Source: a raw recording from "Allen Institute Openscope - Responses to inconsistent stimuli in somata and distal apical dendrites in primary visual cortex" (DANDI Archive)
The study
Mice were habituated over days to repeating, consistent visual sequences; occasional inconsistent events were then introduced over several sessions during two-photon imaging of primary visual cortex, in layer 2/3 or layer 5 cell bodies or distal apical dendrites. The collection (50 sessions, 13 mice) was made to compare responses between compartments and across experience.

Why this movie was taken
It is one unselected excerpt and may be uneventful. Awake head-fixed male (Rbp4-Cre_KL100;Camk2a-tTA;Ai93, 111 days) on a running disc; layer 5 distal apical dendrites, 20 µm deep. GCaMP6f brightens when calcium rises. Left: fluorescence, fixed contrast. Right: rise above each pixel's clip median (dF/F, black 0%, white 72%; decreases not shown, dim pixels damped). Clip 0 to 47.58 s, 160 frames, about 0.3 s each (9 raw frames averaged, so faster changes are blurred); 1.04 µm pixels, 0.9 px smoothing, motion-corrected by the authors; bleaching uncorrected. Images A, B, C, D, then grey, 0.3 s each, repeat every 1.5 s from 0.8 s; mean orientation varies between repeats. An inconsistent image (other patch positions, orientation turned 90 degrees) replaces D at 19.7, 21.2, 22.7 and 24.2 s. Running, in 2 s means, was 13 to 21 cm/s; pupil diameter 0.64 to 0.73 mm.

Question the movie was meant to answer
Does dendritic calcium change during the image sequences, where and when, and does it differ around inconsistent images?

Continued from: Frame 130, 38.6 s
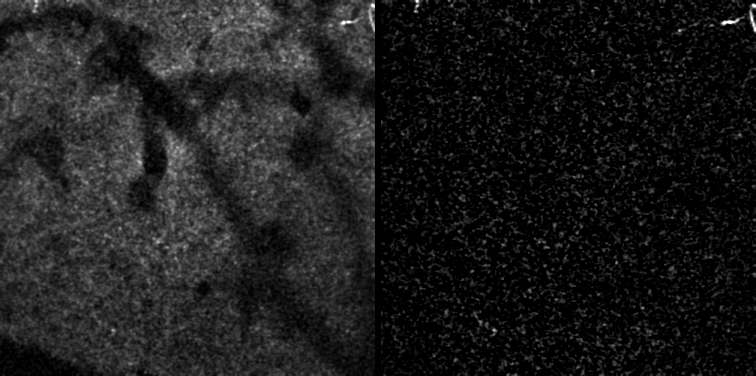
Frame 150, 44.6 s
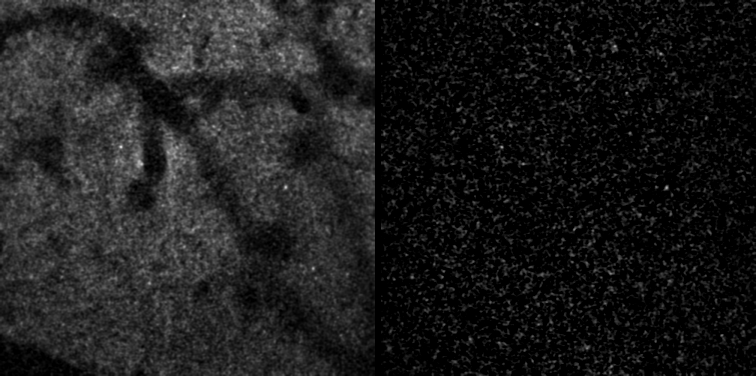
The tuft stays near rest, with only small calcium rises while expected images continue. The intense corner dendrites are back to baseline by 39.2 s, consistent with brief entry followed by extrusion and buffering. Grey giving way to A, the phase in which they rose, recurs four times by 44.6 s without reactivating them, so their event was not a fixed response to that point in the sequence.

One tuft returns. At 40.4 s, at the change from B to C, the curved dendrite and V-shaped piece of 0.0 s rise together again, at a little over half their first strength. Their earlier isolated peaks, at 0.0, 7.5, 15.0 and 18.0 s, also fell on image C. This neuron probably prefers image C, responding on only a few repeats, perhaps those with a suitable orientation.

Other rises are isolated. A spot across the oblique vessel stays raised from 39.5 to 40.4 s, scattered spots at 41.9 s repeat the arrangement seen at 15.6 s, and two short, roughly aligned segments near the far edge appear at 42.5 s. Single spots could be spines with local synaptic calcium entry or branches crossing the plane. This lull contrasts with the wide events around the inconsistent images, though quiet stretches also occurred before them.

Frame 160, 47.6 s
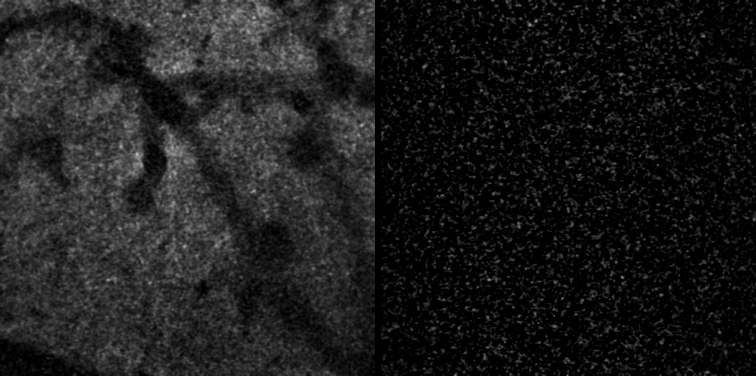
The tuft ends the clip near resting calcium, with one clear but very local event. At 45.2 s, as C gives way to D, a single spot on the near side of the oblique vessel brightens sharply; it began at 44.9 s. It is the spot that was bright with the long thin dendrite at 21.2 s, and the forked branch below rises faintly with it. A branch of that neuron crossing the plane is therefore likelier than a single spine, although the long shaft itself stays at rest. By 46.1 s it is gone, and by 47.6 s nothing stands out.

Over the clip, tuft calcium changed in brief events, and several sets of branches returned as fixed groups. Most showed no lock to the expected images; the curved dendrite and V-shaped piece, which repeatedly peaked on image C, are the exception. Wide events followed the first three inconsistent images, beginning within about 0.3 s and peaking at about 0.6 s, and the fourth drew a weak one. These three were the widest of the clip. That fits a surprise-related response, but smaller wide events during expected images, the turned orientation, slower running and only four closely spaced trials leave it unproven.

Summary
Layer 5 pyramidal neurons extend apical tufts into layer 1, where long-range input meets spikes arriving from the cell body. GCaMP6f reports calcium entry, mainly regenerative dendritic events or back-propagating spikes when long stretches rise together. From 0 to 19.5 s most of the tuft stayed near rest, with sparse events; the widest, at 8.4 s, involved a forked dendrite and its neighbours. Wide activity began at 19.8 s, as the first inconsistent image was shown, and peaked at 20.3 s. Wide events recurred at 21.8 and 23.3 s, the last being the largest of the clip, and a smaller one came at 24.8 s. Most branches then fell within 0.3 to 0.6 s, as expected when entry stops and extrusion and buffering take over. During expected images, wide but smaller events came at 28.4 s and from 31.1 to 32.3 s, the second in the forked group of 8.4 s. Apart from local events at 33.8, 36.8, 38.3 and 45.2 s, the tuft was then quiet, ending near rest.

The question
Partly answered. Dendritic calcium clearly changes during the sequences, in brief events carried by recurring sets of branches. Most sets show no lock to an expected image, but a curved dendrite with a V-shaped piece peaked during image C at 0.0, 7.5, 15.0, 18.0 and 40.4 s. After each inconsistent image the neuropil rose 4 to 5% within about 0.3 s, and wide dendritic events peaked at about 0.6 s after the first three. Those three events covered more dendrite than any during 26 complete expected sequences, while the fourth fell within the expected range. However, similar neuropil rises occurred at 16.2 and 31.1 s. The images were also four closely spaced trials with turned orientation, and running slowed from about 19 to 13 to 15 cm/s between 20 and 24 s. Slowing at 14 to 16 s brought brighter neuropil but no wide event. In another clip from this mouse, four days earlier, the widest event came during expected images. The difference around inconsistent images is therefore clear here, but it cannot be attributed to surprise.

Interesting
1. Fixed sets of branches returned together: the forked group (8.4 and 31.1 s), a thick edge dendrite (8.7 and 29.9 s), and the pair with its short branches (20.3 and 21.8 s). In other layer 5 cells of this area, branches of one tuft rise together (PMC6974354), so each set is probably one neuron. The recurrence is certain, the single-neuron reading likely. Volumetric imaging that traces branches to their parent would test it.

2. Some branches held calcium far longer than most: the forked group (31.1 to 32.3 s) and a straight dendrite with two spots (about 23.3 to 26.0 s, with a dip at 24.8 s). The forked group cleared quickly at 8.4 s, so repeated bursts or plateau potentials are likelier than slow clearance. A slight axial shift could explain the dip. Faster imaging of tuft and cell body together, with NMDA receptors blocked locally, would test the mechanism.

3. The pair was strongly active after the first and second inconsistent images but only slightly after the third, when other branches dominated. Vessel outlines stayed in place, so a change of focus has no clear support, and different neurons may have responded to different trials through orientation preference or adaptation. Confidence is moderate. Many repeats, including the turned orientation as an expected image, would help.

